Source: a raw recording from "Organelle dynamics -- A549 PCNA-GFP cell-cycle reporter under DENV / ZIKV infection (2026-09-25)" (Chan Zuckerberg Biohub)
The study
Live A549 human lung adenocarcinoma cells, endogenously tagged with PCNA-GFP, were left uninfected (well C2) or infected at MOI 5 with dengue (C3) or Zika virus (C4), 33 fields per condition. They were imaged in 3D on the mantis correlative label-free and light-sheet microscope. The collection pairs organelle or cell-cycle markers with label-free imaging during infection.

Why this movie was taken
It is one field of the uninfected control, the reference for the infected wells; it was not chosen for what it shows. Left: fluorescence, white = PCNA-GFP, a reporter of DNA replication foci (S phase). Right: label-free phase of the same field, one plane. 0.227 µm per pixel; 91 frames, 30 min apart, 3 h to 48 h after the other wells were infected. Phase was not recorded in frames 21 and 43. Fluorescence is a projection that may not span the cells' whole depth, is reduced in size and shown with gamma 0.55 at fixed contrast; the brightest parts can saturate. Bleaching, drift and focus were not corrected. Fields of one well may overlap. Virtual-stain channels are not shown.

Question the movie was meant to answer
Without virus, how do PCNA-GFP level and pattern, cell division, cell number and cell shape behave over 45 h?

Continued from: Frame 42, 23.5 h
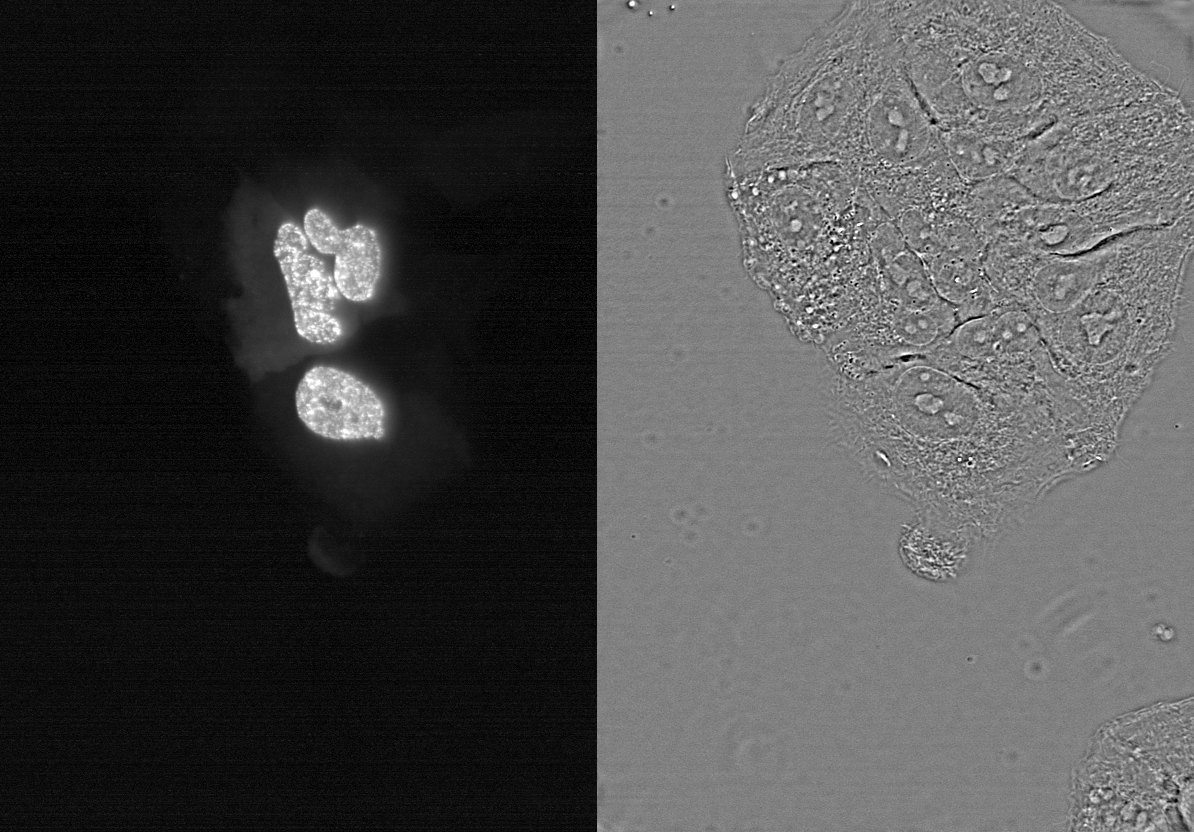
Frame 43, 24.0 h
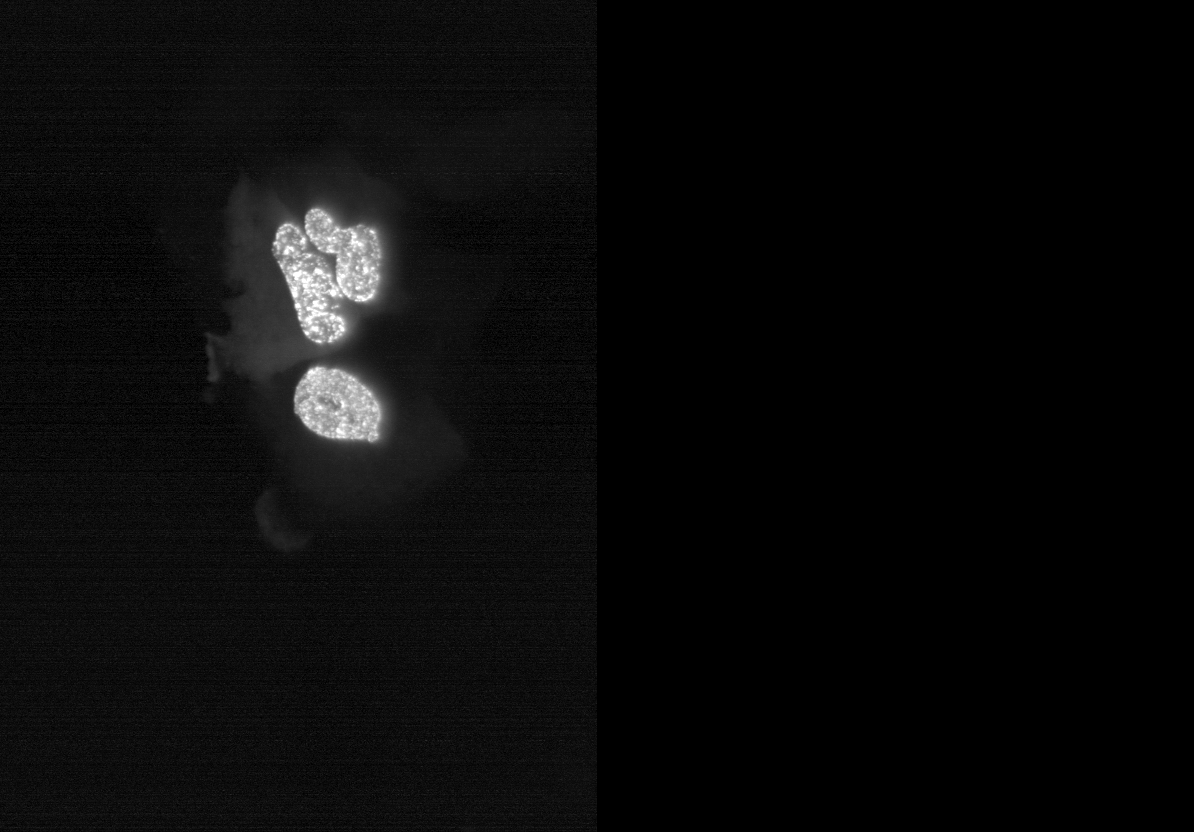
Both daughters are progressing through S phase, and the sister that lagged now seems to be following the long nucleus toward a later pattern. Its PCNA foci are a little coarser against darker nucleoplasm, while the long nucleus has gathered more bright clusters through its middle, as expected when clamps concentrate on later-copied domains. A focus change could add to this contrast, so the shift is tentative. The small body still meets the sister's nucleus through a broad neck and shares its pattern, consistent with a lobe.

The lower cell is still replicating, about 8 h in, with dense, fine foci and no clear late pattern.

Free edges are remodelling faster than the nuclei. The lower cell's swollen lobe now lies at least 10 µm along its margin, so it either travelled or was replaced by a new ruffle or bleb. The long-nucleus daughter has probably pushed a narrow, PCNA-containing fold past its former edge. Without phase, neither attachment nor GFP-poor cells can be checked.

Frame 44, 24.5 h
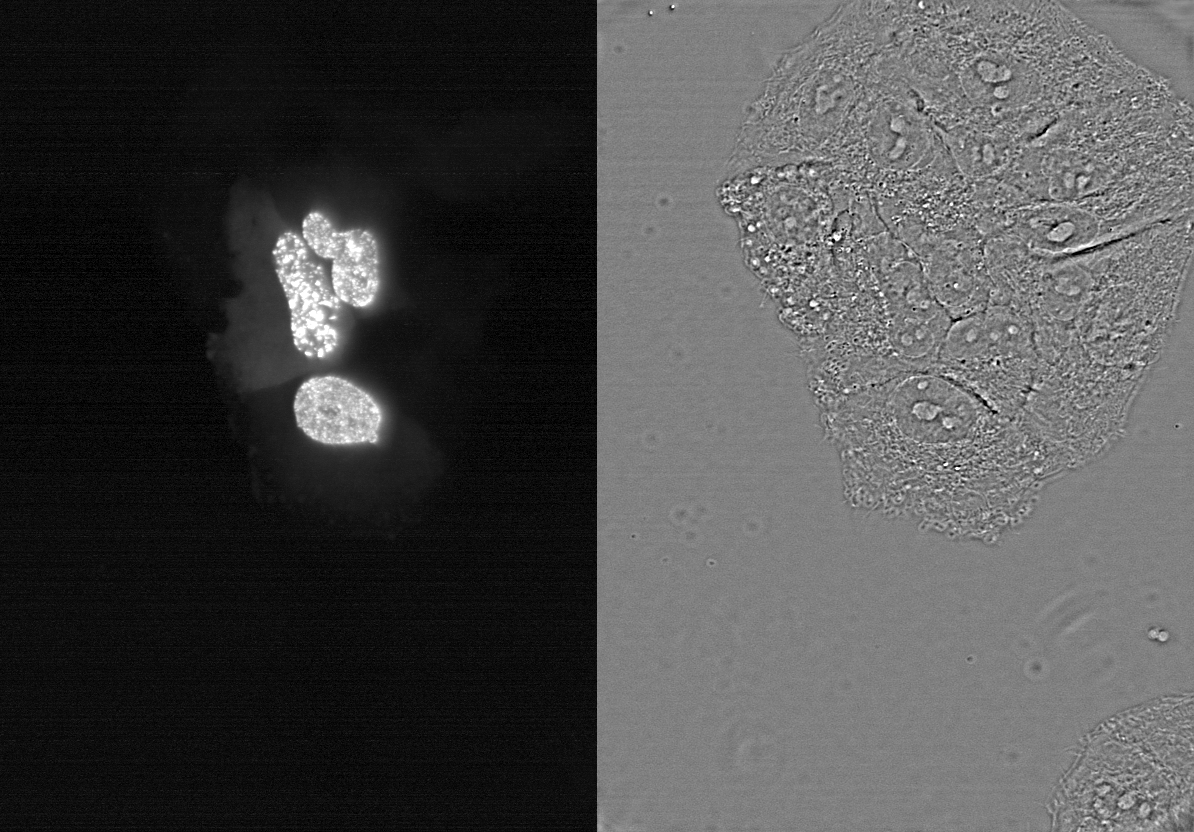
The long-nucleus daughter has moved clearly into a late S-phase pattern, about 12 h after S phase began. Its PCNA now sits in fewer, larger and brighter clusters against darker nucleoplasm, as expected when clamps leave finished sites and gather on late-copied heterochromatin. The lower nucleus keeps its fine texture in the same frame, so a focus change alone is unlikely to explain this and the shift suggested at 24.0 h is better supported. The sister shows coarser clusters too, mainly toward one end, so she probably still trails. The small body remains joined to or touching her nucleus.

The lower cell's swollen lobe has gone within half an hour, which fits a transient ruffle or bleb better than lasting protrusion. Its free margin is attached but frilled, with small beads and short fibres suggesting active ruffling or slight retraction. The other daughter's narrow fold has also shrunk.

With phase restored, the sheet remains continuous, and the marginal cell is flat with a visible nucleus, though still rich in refractile granules.

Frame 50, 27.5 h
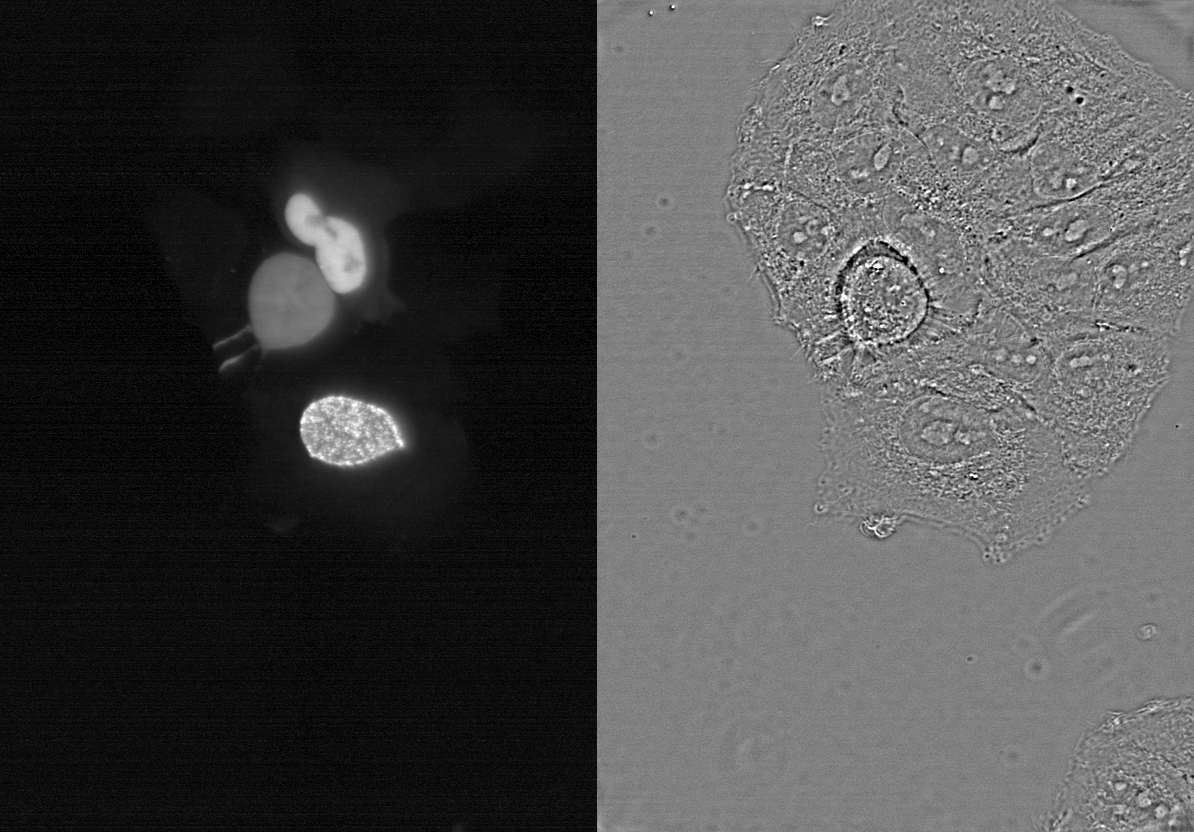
The long-nucleus daughter has finished replicating and entered mitosis about 22 h after its birth. Its PCNA clusters were still bright at 25.0 h but gone by 25.5 h as the last clamps unloaded, ending an S phase of about 13 h. A G2 of about 2 h followed, with even PCNA around dark nucleoli. By 27.5 h the cell is a sphere held by PCNA-filled retraction fibres, and PCNA fills it evenly, so its nuclear envelope has broken down. No daughters are visible yet.

Her sister, who began S phase first, finishes about 1.5 h later: a few peripheral foci remained at 26.5 h and none at 27.0 h, so her S phase took about 15 h and she is now in G2. The small body lost its foci with her and joins her nucleus by a broad neck, strongly supporting a lobe.

A GFP-poor cell at the opposite margin also divided: it drew in on retraction fibres at 25.0 h, spread again by 25.5 h, and two nucleolated nuclei had replaced its one by 26.0 to 26.5 h.

The lower cell still replicates after about 12 h, with foci now lining its nuclear rim, suggesting mid S. The marginal cell has lost most of its beads.

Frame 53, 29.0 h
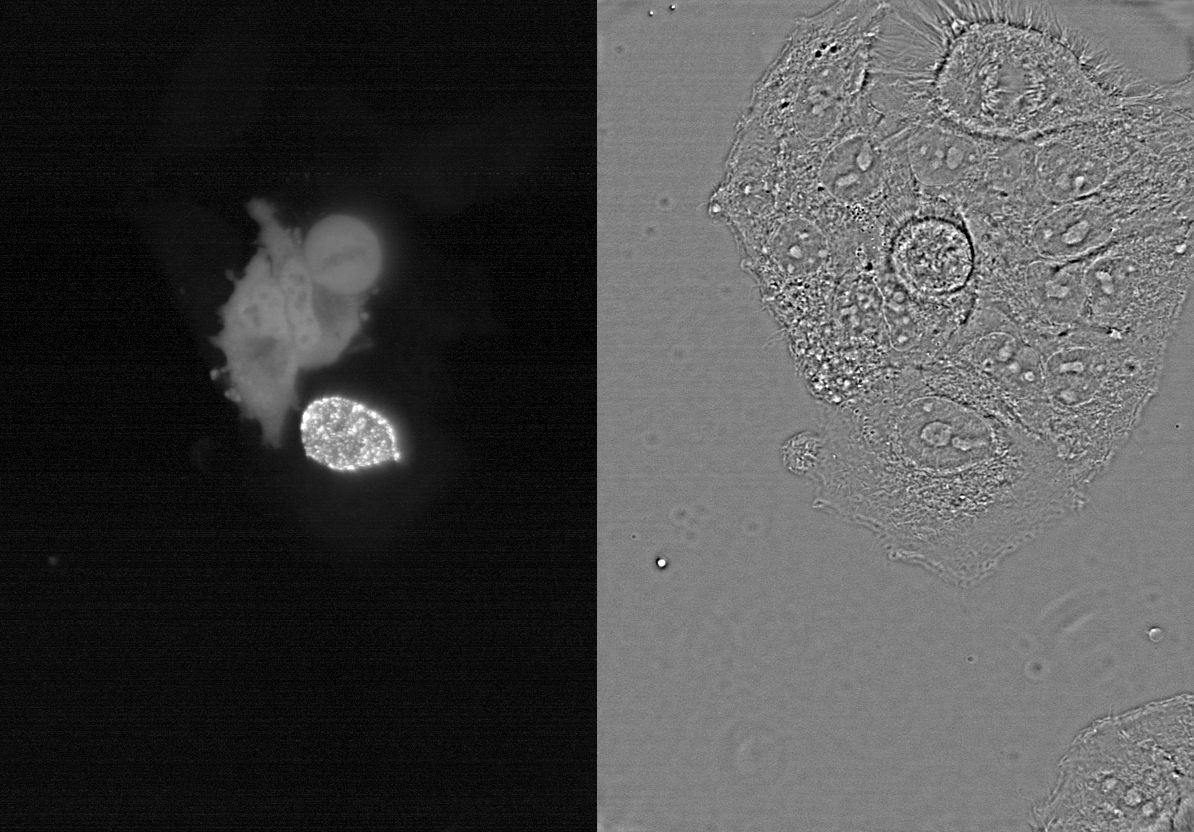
The two sisters have now both reached mitosis, keeping the 1.5 h lag they showed at the end of S phase. The long-nucleus cell divided by 28.0 h. By 28.5 h her daughters were respreading with ragged edges and had re-formed nuclei with dark nucleoli, but PCNA remains only slightly above cytoplasmic level, so import is just beginning, as after the previous division.

Her sister rounded between 28.5 and 29.0 h, after a G2 of roughly 1.5 to 2 h. PCNA fills her except along one dark bar, probably the metaphase plate, whose condensed chromosomes exclude it. The lobe is no longer distinct, so its chromosomes may have joined the common plate.

A GFP-poor cell at the island's far end lost its nucleoli by 28.5 h and has now withdrawn, trailing retraction fibres around a spindle-like centre, probably metaphase or early anaphase.

The lower cell is still replicating after about 13 h, with foci perhaps slightly coarser. Its swollen lobe appeared at successive places along the edge, favouring a travelling ruffle or bleb.

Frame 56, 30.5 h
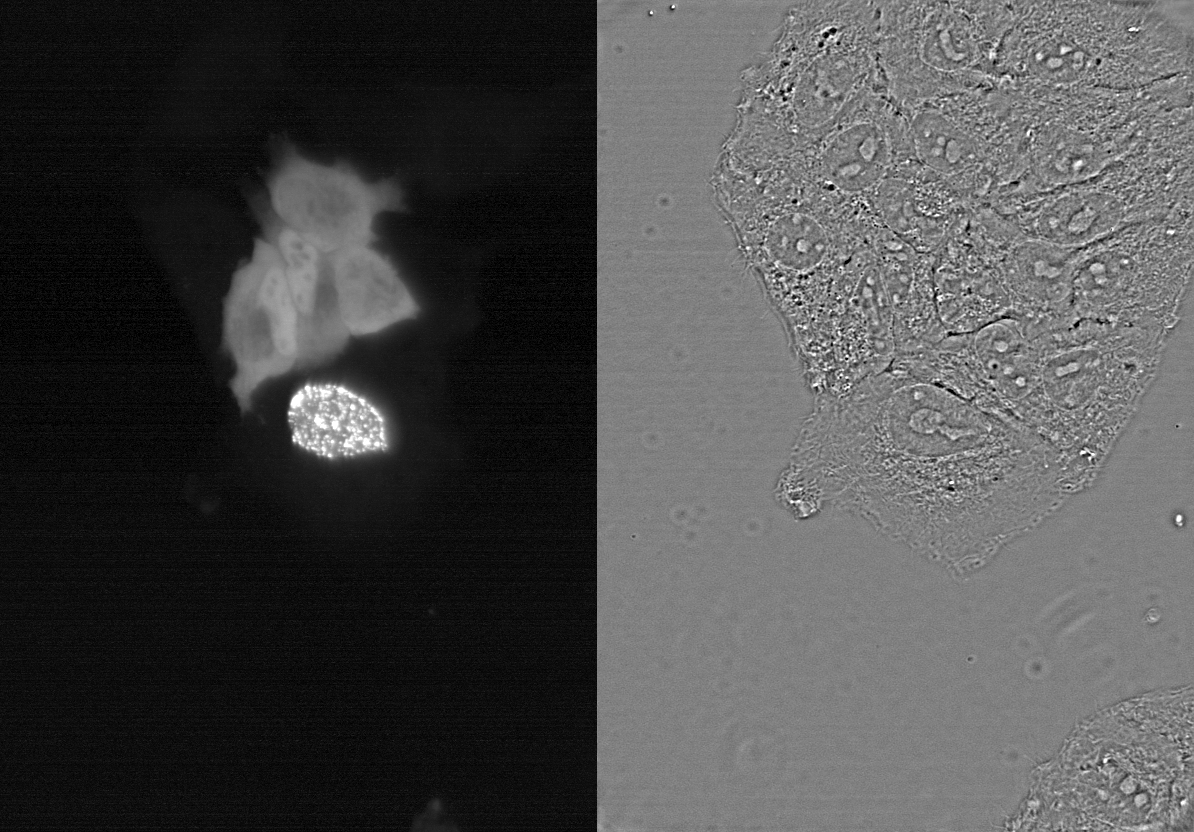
The sister has completed mitosis, so the original PCNA-GFP cell has now produced four granddaughters. Her metaphase cell at 29.0 h had become two respreading daughters by 29.5 h, which supports the dark bar being a metaphase plate and gives a birth-to-birth cycle of about 24 h, against about 22.5 h for the other sister. The new nuclei still hold no more PCNA than the cytoplasm, though outlines and nucleoli are emerging; no separate small body is evident, but contrast is too low to exclude one. The older pair, about 2.5 h after division, has clearer nuclear PCNA around dark nucleoli, so import is advancing in early G1. Both these nuclei are elongated, perhaps squeezed by crowding.

The GFP-poor mitotic cell had flattened by 29.5 h, and two nucleolated nuclei now occupy its place, so it probably divided too.

The lower cell, about 15 h into S phase, has somewhat coarser, more separate foci, suggesting progress toward late replication. Its swollen lobe shrank, then re-formed near its earlier site, favouring repeated local protrusion over one steadily travelling wave.

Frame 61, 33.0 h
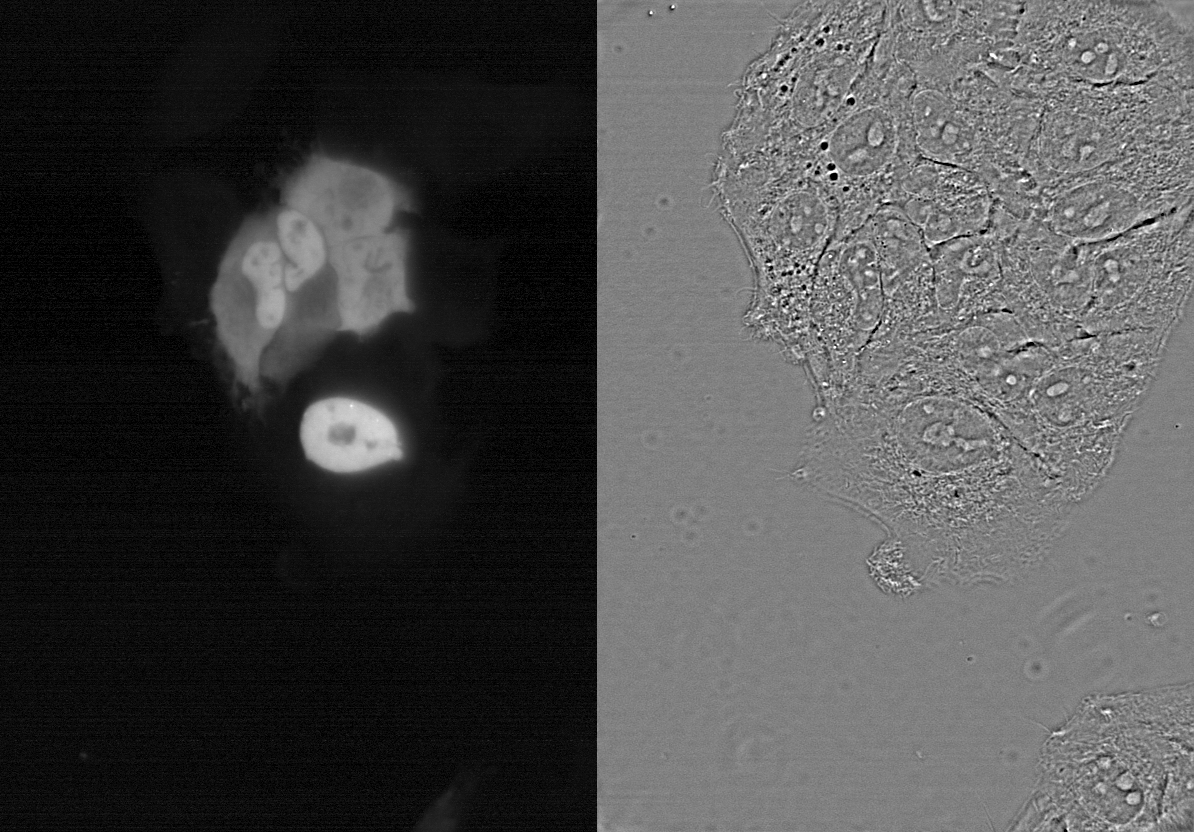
The lower cell has essentially completed DNA replication and is entering G2, after an S phase of about 17.5 h against about 13 h for the long-nucleus cell. Its PCNA foci became fewer and coarser by 32.0 h, were sparse by 32.5 h and have almost all gone. As clamps unloaded from finished sites, the freed PCNA spread evenly through the nucleoplasm, exposing the nucleolus as a dark gap. During S phase the nucleus widened by about a third, from roughly 230 to 310 µm² in outline, probably as DNA and imported protein filled it, although flattening could contribute.

The older granddaughter pair continues importing PCNA and has no foci, consistent with G1; both nuclei are indented or lobed, so this shape recurs after division. The younger pair lags: about 3.5 h after division its nuclei barely exceed the cytoplasm, whereas the older pair was clearer at 2.5 h. Slow import or a leaky envelope could explain this, though thick overlying cytoplasm may mask accumulation.

One older granddaughter extended a tapered process beyond the island from 31.0 to 32.0 h, then largely withdrew it. The lower cell's ruffle or bleb shifted back and forth along its edge, again favouring repeated protrusion over one steadily travelling wave.

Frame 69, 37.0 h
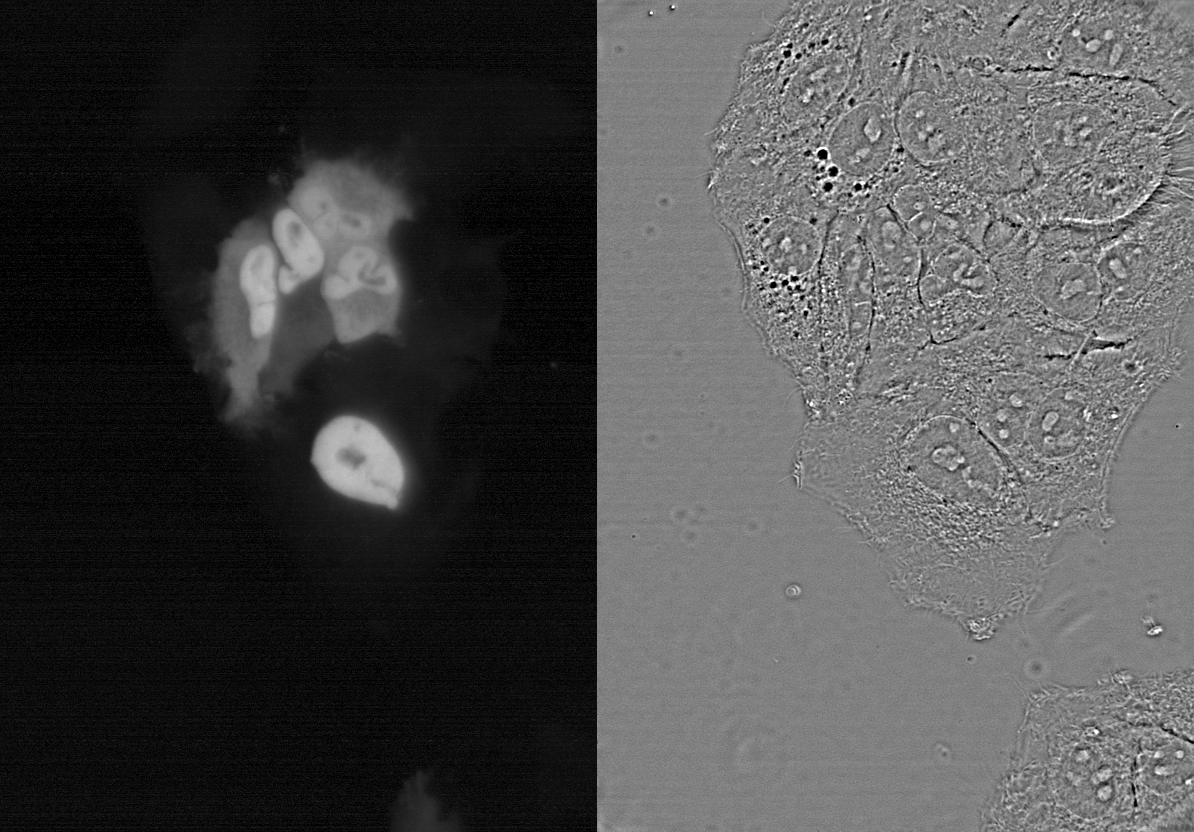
The lower cell remains in G2 about 4 h after its replication foci almost disappeared, twice the 1.5 to 2 h of the other dividing cells. Its last sparse foci were gone by 34.0 h, and PCNA has stayed even since. Simple cell-to-cell variation or a G2 checkpoint delay could explain this. Its nucleus has turned obliquely while its free edge advanced into a blunt tongue; the ruffle moved along this edge and shrank.

The older granddaughters show no foci about 9 h after division, so their G1 already exceeds their mothers' 6 to 7 h. Each nucleus is lobed, one with a small, narrow-necked or adjoining body. The younger pair is slowly catching up: one folded nucleus now clearly exceeds its cytoplasm, so slow import fits better than a persistently leaky envelope there; its sister remains faint.

At 37.0 h a GFP-poor cell has contracted behind a smooth border on retraction fibres. Its nucleolus, clear at 36.0 h, had faded by 36.5 h and irregular dense material now lies in its centre, so it is probably in mitosis though not fully rounded. The nucleolated nucleus just beside it belongs to a neighbour that still looks interphase.

